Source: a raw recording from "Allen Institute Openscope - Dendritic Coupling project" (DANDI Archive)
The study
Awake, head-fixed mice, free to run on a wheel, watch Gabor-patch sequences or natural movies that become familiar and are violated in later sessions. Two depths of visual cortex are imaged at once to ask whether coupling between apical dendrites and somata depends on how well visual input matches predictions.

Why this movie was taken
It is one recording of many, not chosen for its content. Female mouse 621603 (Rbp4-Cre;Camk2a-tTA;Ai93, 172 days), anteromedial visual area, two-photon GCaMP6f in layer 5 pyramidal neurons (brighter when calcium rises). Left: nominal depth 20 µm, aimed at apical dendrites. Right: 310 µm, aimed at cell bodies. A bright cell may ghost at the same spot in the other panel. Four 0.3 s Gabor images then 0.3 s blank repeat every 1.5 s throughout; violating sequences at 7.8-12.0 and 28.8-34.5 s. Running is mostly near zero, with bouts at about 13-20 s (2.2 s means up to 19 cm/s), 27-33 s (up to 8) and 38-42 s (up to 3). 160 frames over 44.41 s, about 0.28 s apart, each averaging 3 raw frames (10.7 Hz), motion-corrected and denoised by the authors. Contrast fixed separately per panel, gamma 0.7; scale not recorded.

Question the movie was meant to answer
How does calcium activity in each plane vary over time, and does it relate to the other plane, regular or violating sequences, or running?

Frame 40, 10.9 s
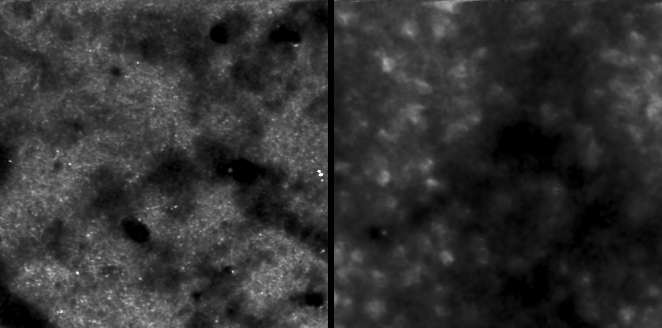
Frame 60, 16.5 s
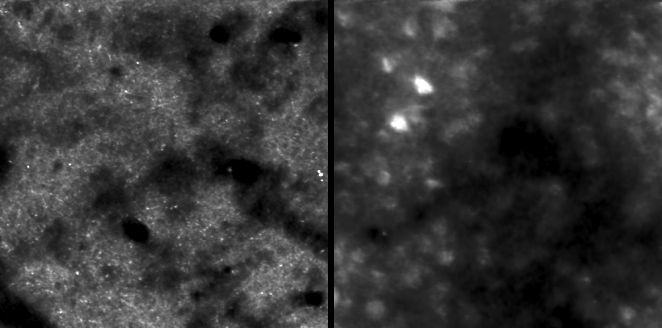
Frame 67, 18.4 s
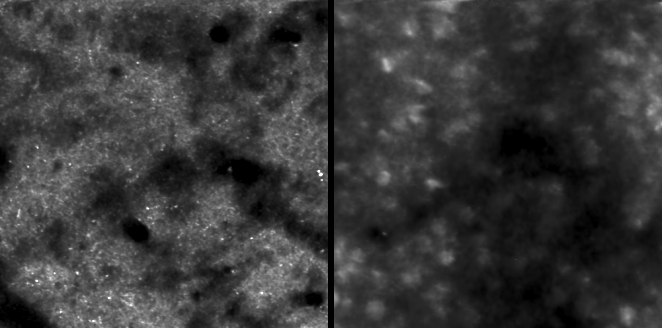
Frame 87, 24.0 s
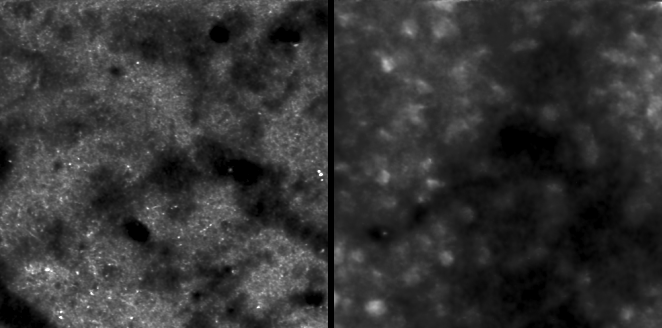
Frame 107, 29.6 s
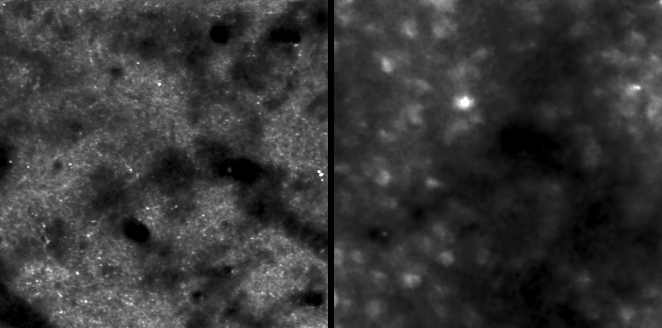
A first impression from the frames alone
One recurring tuft group may fire only in the middle of the image sequence, although pooled tuft events show no preferred time. Taking sequence starts at 0.3 s plus multiples of 1.5 s (from violation onsets at 7.8 and 28.8 s), the eight noted events (8.1, 17.3, 18.7, 22.1, 24.9, 32.4-32.7, 35.2-35.5, 39.9 s) all fall about 0.3-0.9 s into a sequence, so during the second or third image. None falls in the fourth image, the blank or the first image. The group skips most sequences. It takes part at rest, while running, and in regular and violating sequences. Reliable timing with unreliable participation would suit cells tuned to one image or transition but gated by internal state. Pooling cells with different preferences would hide it. The pattern was found after the fact in eight events, with about 0.3 s timing error.

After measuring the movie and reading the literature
One dendrite group keeps time with the images
In one 44-second recording, a set of nerve-cell branches lit up strongly in 8 of 29 image sequences, each time starting in the same half-second window of the sequence; this is probably a sparse visual response, but weaker events stray from the window and the result could not be repeated in another movie.

Two limits come first. The decisive test, this group over the whole session with true image times and orientations, cannot be run on a clip holding about 1% of the recording. And the timing weakens when small events are let in: 8 of 8 tuft rises fall in the window at a high threshold, 8 of 9 at a middle one and 8 of 10 at the lowest, where p is 0.075.

What is seen is clear. Scattered sharp branches at the lower left of the tuft plane flash together, with seed traces correlating at 0.86-0.96, as one layer 5 tuft is known to do. A few co-active cells are not excluded. Strong events occur in 8 of 29 sequences and, with fitted onsets, start 0.30-0.67 s in. R is 0.905, and a blind period scan peaks at 1.5015 s. A deep cluster that follows the group has 12 of 13 rises at 0.25-0.76 s, the stray being at 3.0 s. It shares events with the tuft, so it is not a second test.

The group was picked after the fact. Over 36 groups the family-wise p is 0.003 with fitted onsets, 0.04 with frame times and 0.13 for automatic extraction, which missed one event. I put real stimulus locking at about 75%.

Cause is untested. The image cannot be named: after visual and indicator delay, late image 1 or image 2 fits at least as well as image 3. Five of 8 events coincide with rises of the rest of the tuft plane, so shared population drive contributes. Why 21 of 29 sequences are skipped is open. Running shows no clear link (tuft p 0.68, deep p 0.12), but numbers are small. In the predecessor design orientation changed between sequences; if so here, plain orientation tuning would cause skipping without any internal gate.

It does not yet repeat. The same field next day lacked the co-firing group. In 4 other Gabor movies, 1 of 8 panels had pooled phase at p<0.05, uncorrected, and none had an excess of locked groups. The natural-movie control was unusable.

Could processing produce it? Each panel is a single plane, so there is no depth projection. Averaging 3 raw frames and the authors' denoising can blur onsets by about a frame, but neither carries a 1.5 s rhythm, which is 5.37 frames; dark vessels show none. Excerpting could: a lucky 44 s remains possible and is counted under chance.

Nearest opened work is PMC10860604, with the same stimulus format in V1 but averaged. Element-selective cells and tuft-wide events are known. What is left is one well-timed AM example.

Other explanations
1. Chance after picking one group: about 25%. For: automatic family-wise p 0.13, strays at low threshold. Against: family-wise p 0.003 with fitted onsets.
2. A wider population burst rather than this group's own tuning: contributor, about 35%. For: 5 of 8 events (18.6, 22.0, 32.3, 35.2, 39.8 s) coincide with rises of the tuft plane without the group's pixels, r 0.54. Against: 3 of 8 (8.2, 17.2, 24.8 s) do not; population rises are only loosely phased, R 0.41.
3. Skipping set by stimulus content (orientation may change between sequences): about 55%, cannot be tested, orientations not supplied. No fixed 4-sequence cycle.
4. Skipping set by internal state: about 30%, mostly untested. Running: tuft 4 of 12 sequences with running against 4 of 17 without, p 0.68; deep 7 of 12 against 4 of 17, p 0.12. Small samples, so an effect is not excluded. Violations: tuft 2 of 7 against 6 of 22, p 1.0.
5. Artefact (screen light, aliasing, averaging, splice): under 5%. Three dark vessel patches show no special 1.5 s power; 1.5 s is 5.37 frames; frame differences show no duplicated frames.

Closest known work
Nearest opened: PMC10860604 (passages): layer 5 tufts and somata viewing 0.3 s A-B-C-D-G Gabor images; mean orientation random per sequence; orientation information rises from A to D. Differs: V1, averages rather than one group's event times.
PMC10192216 (passages): its data descriptor; confirms orientation drawn per sequence.
PMC6974354 (passages): sibling branches of a layer 5 tuft fire together (r 0.92); vision and running raise tuft activity. Explains the branch group; no sequence phase.
PMC10849505 (passages): V1 layer 2/3 cells selective for elements of ABCD sequences, with peaks across the sequence. Differs: somata, V1, gratings.
PMC11677229 (abstract only): selective tuft events in barrel cortex.
Left as new: only that one AM tuft group, in one clip, shows this timing.

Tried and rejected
Circular shifting, as proposed: against a periodic stimulus it rotates all phases without changing their concentration. Replaced by interval shuffles, a period scan and co-activity-preserving block shifts.
Earlier claim that some other mice repeat the clustering: withdrawn after the co-activity-preserving test.
Is the group unique? 8-9 of 36 groups in this movie have p<0.05 (1.8 expected). Without the group and deep cluster, 2 of 8 tuft (p 0.08) and 5 of 26 deep groups (p 0.03) remain: suggestive only. Period scans over all groups are weak: tuft top 2.6%, deep only top 10.6% with best period 1.71 s.
Pooled phase: tuft p 0.06, both planes p 0.23; tuft without the group p 0.25. This agrees with the first reader that pooled tuft events show no secure preferred time.
Average of skipped sequences: no response seen, but decay from earlier events contaminates early bins.
Next-day tracking failed.
Saturation: up to 31% of streak pixels clip at event peaks, the deep cluster none; this affects amplitudes and may bias fitted onsets slightly.

